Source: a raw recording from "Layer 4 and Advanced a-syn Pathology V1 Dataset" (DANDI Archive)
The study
Alpha-synuclein preformed fibrils, which seed Lewy-like aggregates, were injected into mouse primary visual cortex (V1), and neuronal calcium was later imaged there in living mice. One group was imaged 3-6 months after injection for layer 4, another (Thy1-jRGECO1a mice) at 11-13 months for advanced pathology.

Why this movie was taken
It is one of many recordings collected to follow V1 activity; nobody chose it for what it shows, and it may be uneventful. It shows Thy1-jRGECO1a mouse 1215, 13 months after injection; the file does not say whether it received fibrils or was a control. The run is labelled DG, read as drifting gratings; stimulus times are not stored. Two-photon imaging of jRGECO1a, a red calcium indicator in excitatory neurons that brightens when they fire; it does not label aggregates. Left: fluorescence, fixed contrast. Right: same field, rise above each pixel's 30th percentile in this clip, black 0% to white +20%; fine speckle is noise, embossed edges are tissue motion. The clip covers 0-59.6 s of a longer run: 150 frames, 0.4 s apart, each averaging 4 raw frames (10 Hz), rigidly aligned (shifts up to 7 px) and smoothed, so brief events are blurred. Bleaching is not corrected. Spatial scale not recorded; the view may be rotated or mirrored.

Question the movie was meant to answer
During a visual stimulation run, does fluorescence in this V1 field change, and if so where, when, and in single cells or across the field?

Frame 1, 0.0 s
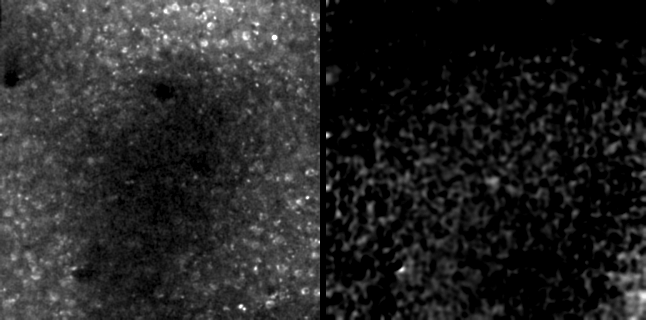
The excitatory neurons of this V1 field are mostly near their baseline, with no clear wave of firing. Their somata appear as small rings or filled spots, the rings probably because jRGECO1a sits in the cytoplasm around a dimmer nucleus. The haze between them is neuropil, the mixed dendrites and axons of many cells. Compact dark gaps are probably blood vessels passing through the plane, and the broad dim centre may be shadow from a vessel above or uneven expression. Steadily bright filled spots need not be active cells: in Thy1-jRGECO1a mice the indicator also accumulates in lysosomes (PMC6181368).

When a neuron spikes, calcium enters through voltage-gated channels and the indicator brightens, then fades within a few hundred milliseconds; its half-decay in responsive V1 cells of these lines was about 0.11-0.18 s (PMC6181368). V1 cells typically prefer particular grating orientations, so drifting gratings should recruit sparse subsets, while arousal or locomotion can lift a whole field. Neuropil also responds to gratings, more reliably than single somata (PMC5519560). The wider study asks how alpha-synuclein aggregation alters this activity, but this mouse's treatment is unknown.

The main rise is a diffuse patch at one corner, spanning more than single somata, which suggests shared neuropil activity or a slight focus shift. One soma-sized spot near the dim centre is also above its reference level and could be an active cell. The bright fleck beside a vessel-like gap is probably tissue motion. The cell-rich margin sits below its reference level, so it must be brighter for much of the clip.

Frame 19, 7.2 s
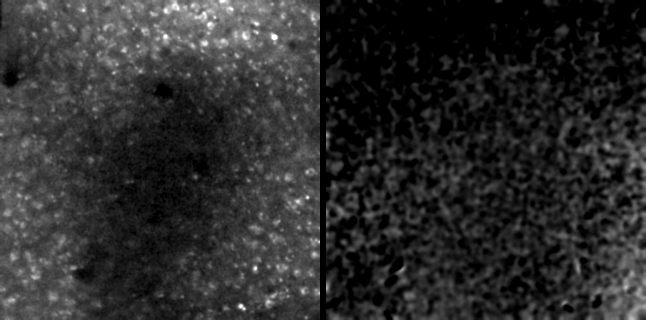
Neuropil across the lower and lateral parts of the field brightens together by 7.2 s, after about 6 s of mostly low, patchy signal. The rise is shallow, spreads between somata and is strongest toward the corner that was already raised, so no sparse set of tuned cells stands out. Shared synaptic drive, from a grating or from arousal, could raise calcium in many dendrites and axons at once. However, paired bright and dark edges appear at the vessel-like gap and around bright cells, and the somata lose contrast, so the tissue has moved. A focus change may therefore explain part of the rise, and a body movement could cause both.

The soma-sized spot near the dim centre does not behave like a neuron clearing calcium after one burst. It dims by 1.6 s, recovers at 2.4 s, dims again by about 4.0 s and is partly up again at 6.0-6.4 s, on a slowly falling background. Repeated firing could do this, but so could noise and small focus shifts in such a dim region. The cell-rich margin remains mostly below its reference level.

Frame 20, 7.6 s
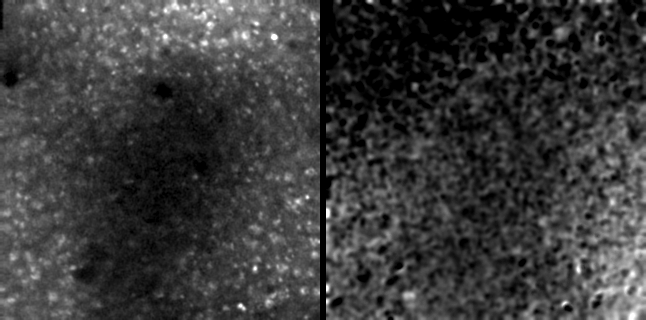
Calcium-linked fluorescence in the neuropil climbs further within 0.4 s. The rise now spans most of the field and is still steepest toward the same corner. The cell-rich margin climbs too, by about 2-3% since 6.8 s, but much of it still lies below reference because it started lower. A quick, graded increase across so many processes would fit shared synaptic input or arousal reaching many excitatory neurons at once, rather than a few orientation-tuned cells.

A few soma-sized spots also stand out from the haze, including one near the lower margin that was weaker at 7.2 s. These may be cells firing with the population, but one frame cannot separate them from cells moving into focus.

Motion remains a serious alternative: many bright somata now read as dark spots with brighter surroundings, and the raw cells look softer. Sideways blur moves light from somata into the neuropil but would not raise the average over a whole region, which is up by about 7% toward the corner. A depth shift could, so the size of the neural response is uncertain.

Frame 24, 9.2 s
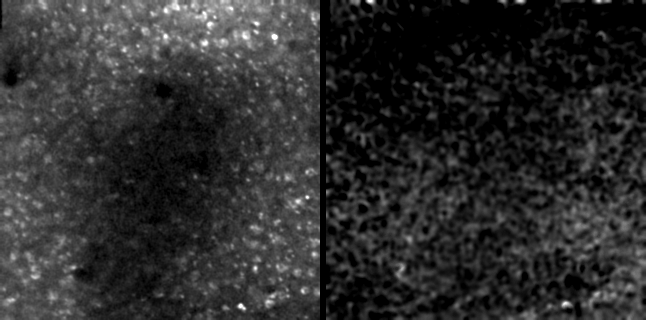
The neuropil response peaks at about 8.0 s, when the lateral and lower field is brightest, then subsides. It is still raised at 8.4 s, clearly weaker by 8.8 s, and by 9.2 s mainly a weaker lateral patch remains. About half of the rise is lost in the first second. That is slower than jRGECO1a's own half-decay in these mouse lines, about 0.11-0.18 s (PMC6181368), so the shared drive to many dendrites and axons probably tapers off rather than stopping at once. No sparse group of somata stays bright as the haze fades, so the frames still give no sign of orientation-tuned cells.

Tissue movement also spans this episode: somata look streaked at 8.4 and 8.8 s and sharper again at 9.2 s. The brain settling back into focus could therefore account for part of the fall, and a brief body movement with arousal could have produced both.

The soma-sized spot near the lower margin at 7.6 s weakens by 8.0 s and is lost by 8.4 s, ahead of the neuropil. A short burst of firing or a cell passing through focus would both fade this fast.

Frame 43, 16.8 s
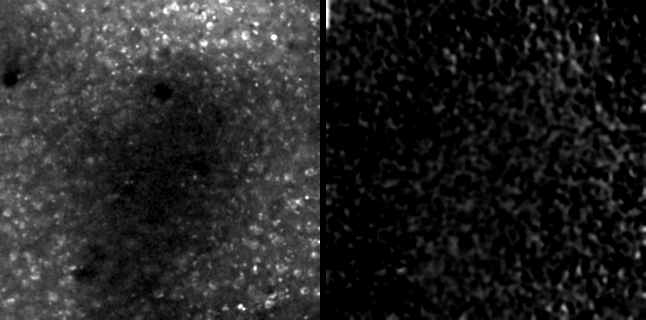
The neuropil settles close to its reference level by 10.4 s, then brightens diffusely twice more, at 11.6 s and about 15.4 s, with a weaker lift midway at 13.6 s. The two larger rises are each weak or gone about 1.2 s later, and the field is quiet again at 16.8 s. Both are strongest toward the lower or lower lateral margin, which suggests that many dendrites and axons repeatedly receive a brief shared input. The spacing of roughly 4 s, counting from the peak at 8.0 s, would fit a repeating grating cycle. Without stimulus times, a few episodes cannot separate that from fluctuating arousal.

Movement is a weaker rival here than at 8.0 s. Somata keep the same contrast throughout both rises. Paired edges flank the lateral somata at 11.6 s, but similar edges are present before and after it and again when the field is quiet, so the tissue is probably holding a small offset rather than jolting with each rise. That makes real calcium increases of about 3% and 2% across the field more plausible, though a small depth shift remains possible. No soma brightens convincingly and stays bright, so tuned single-cell responses are still not evident.

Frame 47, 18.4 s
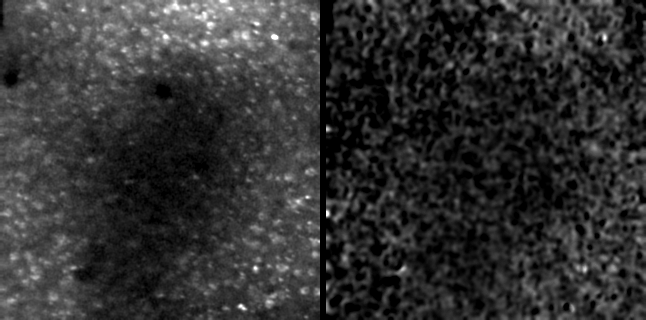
The neuropil stays near its reference level until 17.6 s, lifts faintly across the field at 18.0 s, then brightens clearly by 18.4 s. This fourth broad rise is strongest laterally and toward the lower lateral corner, and it is plain in the cell-rich margin too. That margin rose in the first large episode as well, but from a lower level, so its visibility now partly reflects a slow upward drift. Probably many dendrites and axons again receive a shared drive. The rise may not have peaked, so it neither confirms nor breaks the roughly 4 s spacing.

Movement is again a strong rival: at 18.4 s the somata smear sideways, and many appear as dark spots in brighter surroundings, as when blur spreads their light into the neuropil. Sideways blur alone would not raise the average of a whole region, so calcium or a depth shift must add something. A running or grooming bout could bring both arousal and motion, but behaviour is not shown. The brighter lower lateral fleck sits where edges were already present, so it is not convincing evidence of a single cell firing.

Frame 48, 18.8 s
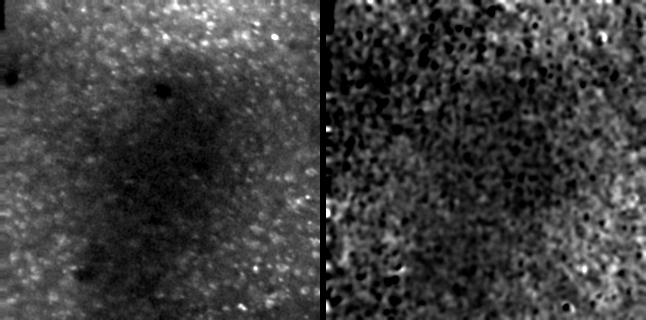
The neuropil calcium signal is still climbing at 18.8 s, so this fourth episode had not peaked at 18.4 s. The rise is now strong along one lateral side and toward its lower corner and weaker on the opposite side. The dim centre gains about 3-4% as well, although the rise display damps dim pixels and makes it look almost silent. Shared synaptic input, amplified where more processes are recruited or better labelled, could produce such a graded rise over about 0.8 s. It still fits a roughly 4 s spacing, but loosely.

A few soma-sized spots in the lower lateral region keep their positions from 18.4 s and brighten, and a small ring near the lateral edge does too. A ring would fit cytoplasmic indicator around a nucleus, so these are better candidates for firing neurons than earlier flecks. However, the somata still look soft and many remain dark against the brighter haze, so blur or a focus shift may inflate the rise and mimic activity in these cells.

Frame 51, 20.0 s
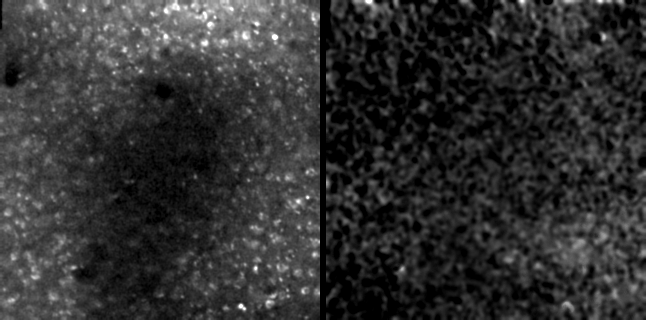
The neuropil response peaks at about 19.2 s and then subsides. By 20.0 s about half of the rise is left across the field, and it is visible mainly as a patch toward the lower lateral corner. Many dendrites and axons are probably clearing calcium after a shared drive. The corner stays most visible mainly because it rose highest, for it loses about as large a fraction of its rise as much of the rest.

This decay is easier to read as calcium than the earlier onset. By 19.2 s the lower lateral haze is still at its brightest while many of the dark soma-shaped spots have filled in, and at 19.6 s it remains raised although the somata look crisp again. Blur alone should have vanished with refocusing, though a slight residual depth offset is possible, and motion probably still inflated the onset.

The ring and soma-sized spots proposed as firing neurons at 18.8 s mostly lose their contrast by 19.2 s and do not outlast the haze, so that reading now looks weaker. The peak keeps the loose 4 s spacing, without showing whether gratings or arousal set it.

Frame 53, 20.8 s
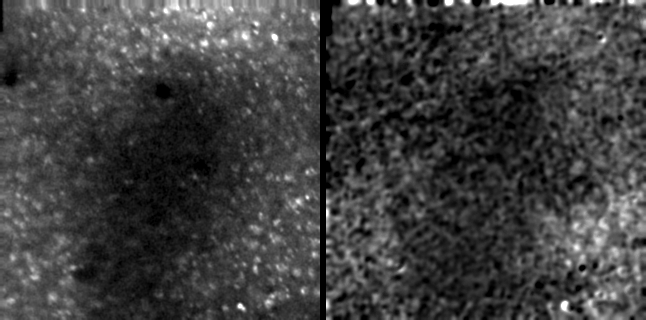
The neuropil toward the lower lateral corner brightens again before it has fully settled, so a second shared drive may be reaching dendrites and axons still clearing calcium from the last episode. The residual patch widens and strengthens slightly at 20.4 s, while the somata still look fairly crisp, then brightens clearly by 20.8 s as a fainter lift spreads to both sides and the cell-rich margin. The local rise before obvious blur favours a calcium contribution, although it is small and a slight depth shift could mimic it.

The larger step at 20.8 s is less secure: somata soften, dark spots appear in the bright haze, and the image edge shows that the tissue was displaced. Several soma-sized spots brighten within the patch, but motion could produce these too.

This rise comes only about 2 s after the previous peak, half the spacing of the earlier ones. It does not by itself break a 4 s rhythm, because the small lift at 13.6 s also fell midway between two larger rises. A grating cycle with an onset and an offset could drive V1 twice per cycle, which is a guess; irregular arousal or movement remains possible.

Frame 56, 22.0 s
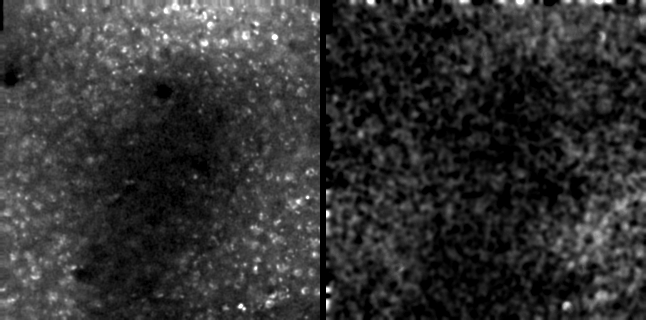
The neuropil response peaks at about 21.2 s and then subsides as many dendrites and axons probably clear calcium. All regions lose roughly half of their height above reference by 22.0 s. The lower lateral patch, which rose highest, therefore still shows most clearly, while the weaker lift on the opposite side and in the cell-rich margin becomes hard to see.

The peak gives better evidence for calcium than the onset did. At 21.2 s dark spots still lie among the somata of the patch, but across the field the somata have already regained about the contrast they had when the field was quiet, just as the signal is highest. By 21.6 s most dark spots have filled in while the patch is still clearly bright. A lingering depth offset remains possible.

Within the patch, a thin oblique streak near the lateral edge keeps its place from 21.2 to 22.0 s as it dims. It could be an active dendrite, but it lies close to very bright somata, so slight displacement could also draw it. Most soma-sized spots seen at 20.8 s fade with the haze, leaving no convincing sustained single-cell response.

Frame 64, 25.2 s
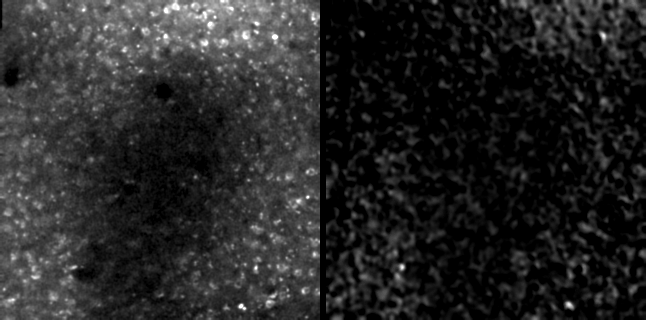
The neuropil brightens a sixth time by 23.2 s, about 2 s after the last peak and 4 s after the one before it. The rise is strongest toward the lower lateral corner, and by 23.6 s a weaker lift covers most of the field, including the cell-rich margin. Probably another shared drive, from a grating or arousal, reaches many dendrites and axons. The somata stay as crisp as at any time so far from before the rise until after its fall, so blur cannot explain it, and this is among the better evidence that the neuropil signal carries calcium. A smooth depth change that spares sharpness is still possible.

The haze evens out by 24.0 s and most of the rise is lost by 24.4 s. By 24.8 s most of the field is near or below reference, staying there at 25.2 s except for a faint lift at one corner of the cell-rich margin. Movement accompanies this last part: the image edge shifts, fine dark structures in the dim centre change, and oblique paired edges flank the lateral somata. The bright fleck beside the vessel-like gap also reappears, more likely displacement than firing.

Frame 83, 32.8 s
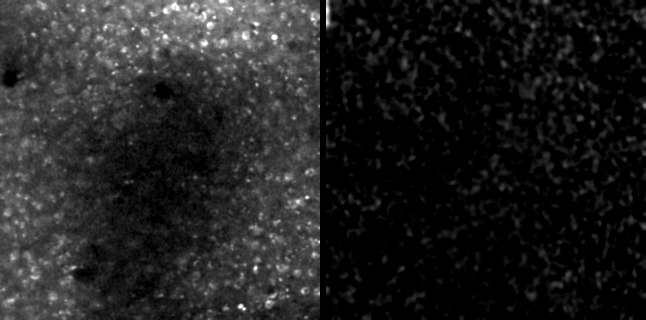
The neuropil is calmer over this stretch, with only weak, shared calcium rises before most of the field sinks to or below reference at 32.8 s. The faint lift at one corner of the cell-rich margin lingers at 26.4 s, then a shallow haze of about 2% spreads across the field from 27.6 s and leans toward the lower lateral corner by 28.8 s. It is weaker at 30.4 s, and a smaller lift follows at 31.2-31.6 s, clearest along the lower margin. These lifts stay loosely on the roughly 4 s spacing of the stronger episodes. That would fit a repeating stimulus whose effect is smaller here, perhaps because arousal is lower between stronger bouts, but neither gratings nor behaviour can be checked.

The somata stay fairly crisp, so gross blur is less of a rival here, but the final drop again coincides with a displaced image edge, and a shift in depth may contribute. The persistent lower lateral fleck borders a very bright filled spot and vanishes at the same time, which fits displacement better than a neuron falling silent. No soma shows a convincing, sustained response.

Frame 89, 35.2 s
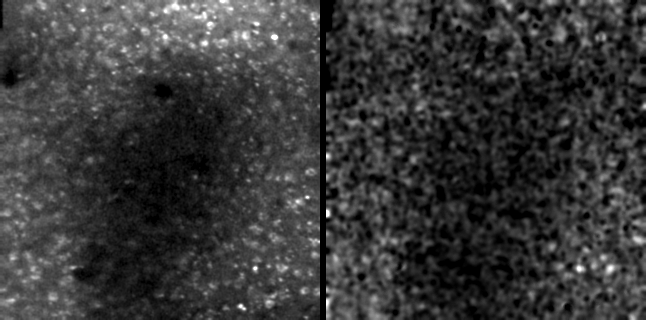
The neuropil recovers slowly from its low point, then brightens sharply by 35.2 s in another field-wide episode. Between 33.6 and 34.8 s a faint lift builds, first toward the cell-rich margin and then across most of the field, while somata remain fairly crisp. Many dendrites and axons may be gradually gaining calcium as background drive or arousal returns, although the tissue easing back from its displaced position would produce a similar ramp.

The last step, within 0.4 s, is strongest laterally and toward both lower corners. Shared drive could cause it, but the image edge shifts and the somata smear at the same moment, so motion probably inflates it.

Two soma-sized spots toward the lower lateral corner brighten abruptly and are candidate firing neurons. At least one overlies an already bright filled spot, however, so displacement could create it. The elongated fleck seen nearby from 33.2 to 34.0 s fades before this step and also looks more like shifted tissue than a spiking cell.

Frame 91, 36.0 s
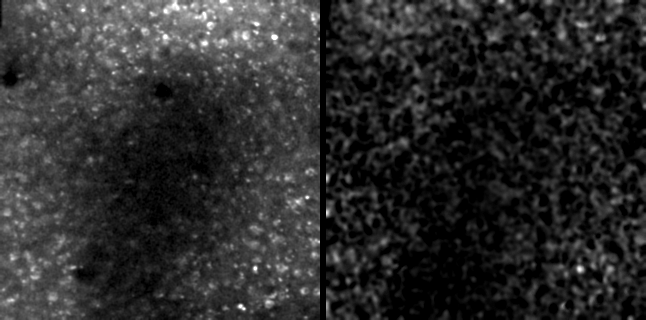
The neuropil response is already near its peak at 35.2 s, holds toward the lower lateral corner at 35.6 s while easing elsewhere, then falls across most of the field by 36.0 s. Dendrites and axons are probably clearing calcium after another brief shared drive. Most of the fall comes within 0.4 s, though, as somata sharpen and the vessel-like gap at the opposite side shifts, so tissue returning toward its earlier plane probably removes part of the signal. Weak lifts remain at the lower lateral corner and along the cell-rich margin.

Of the two candidate neurons, one fades with the haze, as does a pair of spots farther up that side that is clearest at 35.6 s. The other keeps its position and outlasts the haze, making it a better candidate for a cell that fired a burst. It overlies a very bright filled spot, however, so a small residual displacement, magnified by that brightness, could sustain it.

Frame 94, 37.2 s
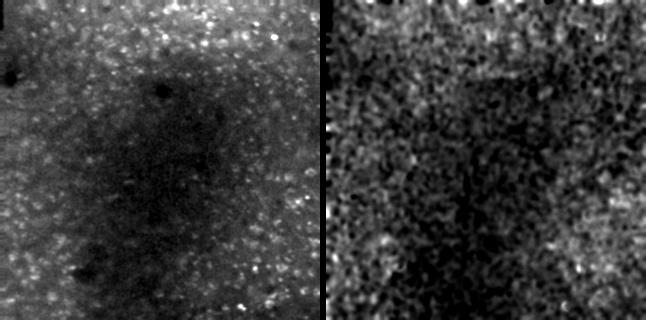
The neuropil brightens again about 2 s after its last peak, in another field-wide episode that is at its highest so far at 37.2 s. Most of the field first sinks close to reference at 36.4 s. By 36.8 s many dendrites and axons brighten together along both sides and the cell-rich margin, and by 37.2 s the lift is strongest laterally above the lower corner, while the dim centre changes least. Probably another shared drive, from arousal or a grating, is arriving, but the image edges shift and somata stretch sideways as the rise begins, so motion probably inflates it.

The spot that outlasted the haze at 36.0 s dims at 36.4 s, then returns slightly displaced and elongated, which weakens my reading of it as a neuron that had fired a burst. A neighbouring spot, faint at 36.4 s, strengthens in place through 37.2 s, and a partial ring appears farther up. Both could be active somata, but each brightens with the movement.

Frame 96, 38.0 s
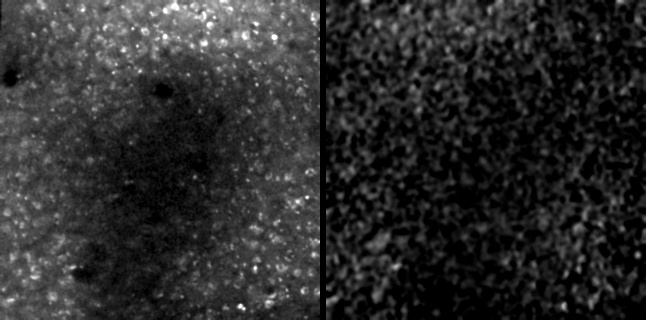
The neuropil response is already past its peak: dendrites and axons across the field probably begin clearing calcium straight after 37.2 s. By 37.6 s the lift has weakened on both sides and along the cell-rich margin, staying clearest toward the lower lateral corner. By 38.0 s only faint patches remain low on both sides and along that margin.

The haze has already dropped at 37.6 s while many somata still look soft, which suggests that calcium clearance contributes to the fall. They sharpen by 38.0 s, however, so tissue returning toward its earlier plane probably removes some of the rest.

The lower lateral spot that strengthened at 37.2 s keeps its place but dims with the haze, so it gives little evidence of independent firing. A small spot nearer the lateral edge remains distinct as the haze fades. It could be an active soma, but its rise is modest and may be residual displacement.

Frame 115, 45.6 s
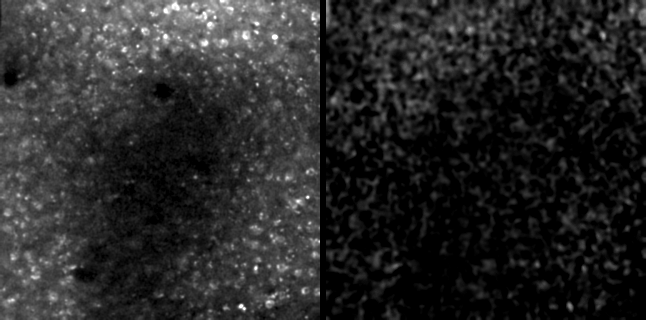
The neuropil goes through a quiet phase and then one modest but field-wide rise. A weak lift persists along the cell-rich margin and one adjoining side at 39.2 s, then most of the field falls below reference by 40.4 s and is lowest, away from that margin, around 41 s. From there the field gains about 3% to a peak near 43.6 s, about as large as the rise at 11.6 s. This rise is strongest along the lower field and both its corners, and lingers at 44.0 s beside the lower vessel-like gap, at the corner opposite the one that usually leads. The somata stay crisp throughout, so a shared calcium rise in many dendrites and axons is plausible. By 45.6 s the haze has withdrawn mainly to the cell-rich margin and neighbouring side.

Fine edge-like streaks at 40.4 s point to movement and the somata soften slightly around 41 s, so a small depth shift may deepen the low phase alongside reduced drive.

The cell-rich margin was mostly below reference early and now sits above it. Bleaching would do the opposite. Its somata have also gained contrast since the start, so slow focus drift is the likelier cause, though rising local activity is not excluded. The possible soma near the lateral edge at 38.0 s is no longer distinct by 39.2 s, and no neuron shows sustained firing.

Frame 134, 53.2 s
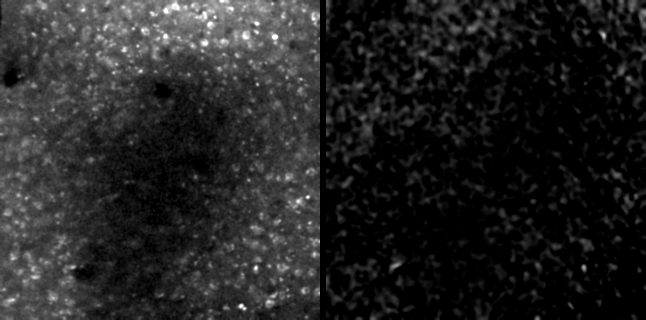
The neuropil keeps brightening in brief local steps, though none matches the earlier episodes. Around 46.8 s dendrites and axons brighten along the cell-rich margin and its adjoining side, with a separate patch on the usual lateral side. As these fade, a sharply placed patch lights up by 47.6 s in the opposite lower corner, beside the lower vessel-like gap. It is gone by 48.4 s and returns at 51.6 s, again by about 3%, while the formerly strongest lateral side stays low. The same corner was last raised at about 43.6-44.0 s, so it repeats every 4 s or so.

This is some of the better evidence for calcium in the clip: the somata stay crisp through both rises, and the patch appears and clears on the same schedule while the rest of the field hardly changes. A steady focus drift or tilt could favour this side but would not make it pulse. Local neuropil driven by a repeating grating is a plausible cause, with the corner that responds changing as the stimulus changes, but stimulus times are not available. Fine horizontal streaks at 50.8 and 52.0 s suggest slight movement as well. The field is mostly low again by 53.2 s.

A small spot near the upper vessel-like gap recurs in place at 46.8 and from 49.6 to 52.0 s, then fades. It could be an active soma, but it overlies an already bright spot, as does displacement-prone tissue elsewhere. The fleck beside the lower gap at 53.2 s more likely reflects motion.

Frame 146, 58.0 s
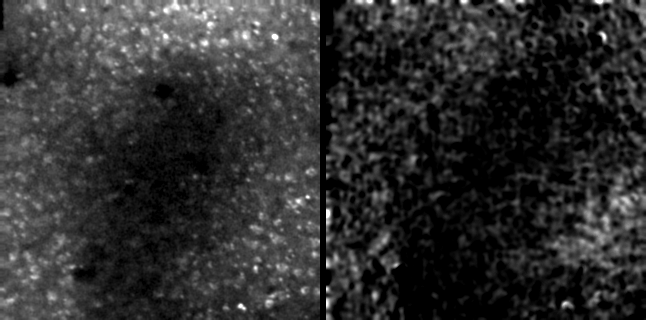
The neuropil enters another broad episode after a further quiet stretch, and the lateral side that had gone low is again the most strongly raised. From 54.0 to 55.6 s dendrites and axons show only faint lifts, mainly on the opposite side, and by 56.4 s most of the field is below reference. Both sides brighten by 57.2 s, and by 58.0 s a graded patch spans many processes above the lower lateral corner, while the dim centre changes little. Shared drive, from arousal or a grating, probably returns here, so any shift in recruitment suggested at 53.2 s did not last.

Movement again accompanies the rise: somata smear obliquely at 57.2 s, and at 58.0 s the image edge is displaced, with dark soma-sized spots in the cell-rich margin. Motion or defocus therefore probably inflates it. Two soma-sized spots appear low on the active side at 57.2 s, at least one over an already bright spot, but vanish while the haze climbs, which favours displacement over sustained firing.

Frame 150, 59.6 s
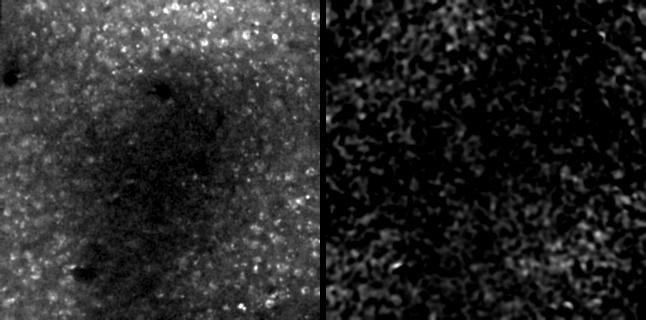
The neuropil response has peaked by about 58.0 to 58.4 s, and dendrites and axons are probably clearing calcium as the clip ends. The lift on the opposite side and in the cell-rich margin weakens first, while the patch above the lower lateral corner stays bright at 58.4 s, narrows to an oblique band by 58.8 s and is faint and broken by 59.6 s. Somata sharpen by 58.8 s and the displaced image edge recovers, so motion probably inflated the wider haze. The slower local fade favours a calcium contribution, although residual depth offset remains possible.

Within the band, one roughly soma-sized spot keeps its place from 58.4 to 59.2 s and then dims. It could be an active cell or a knot of neuropil, and it does not clearly outlast its surroundings. This last peak comes only about 2.4 s after the faint lift at 55.6 s, so it falls off the 4 s spacing and may owe more to the movement. The clip ends with shared, spatially graded fluctuations as its main signal. Their recurrence near 4 s across the clip fits a repeating stimulus better than random arousal, but without stimulus times that link is not proven.

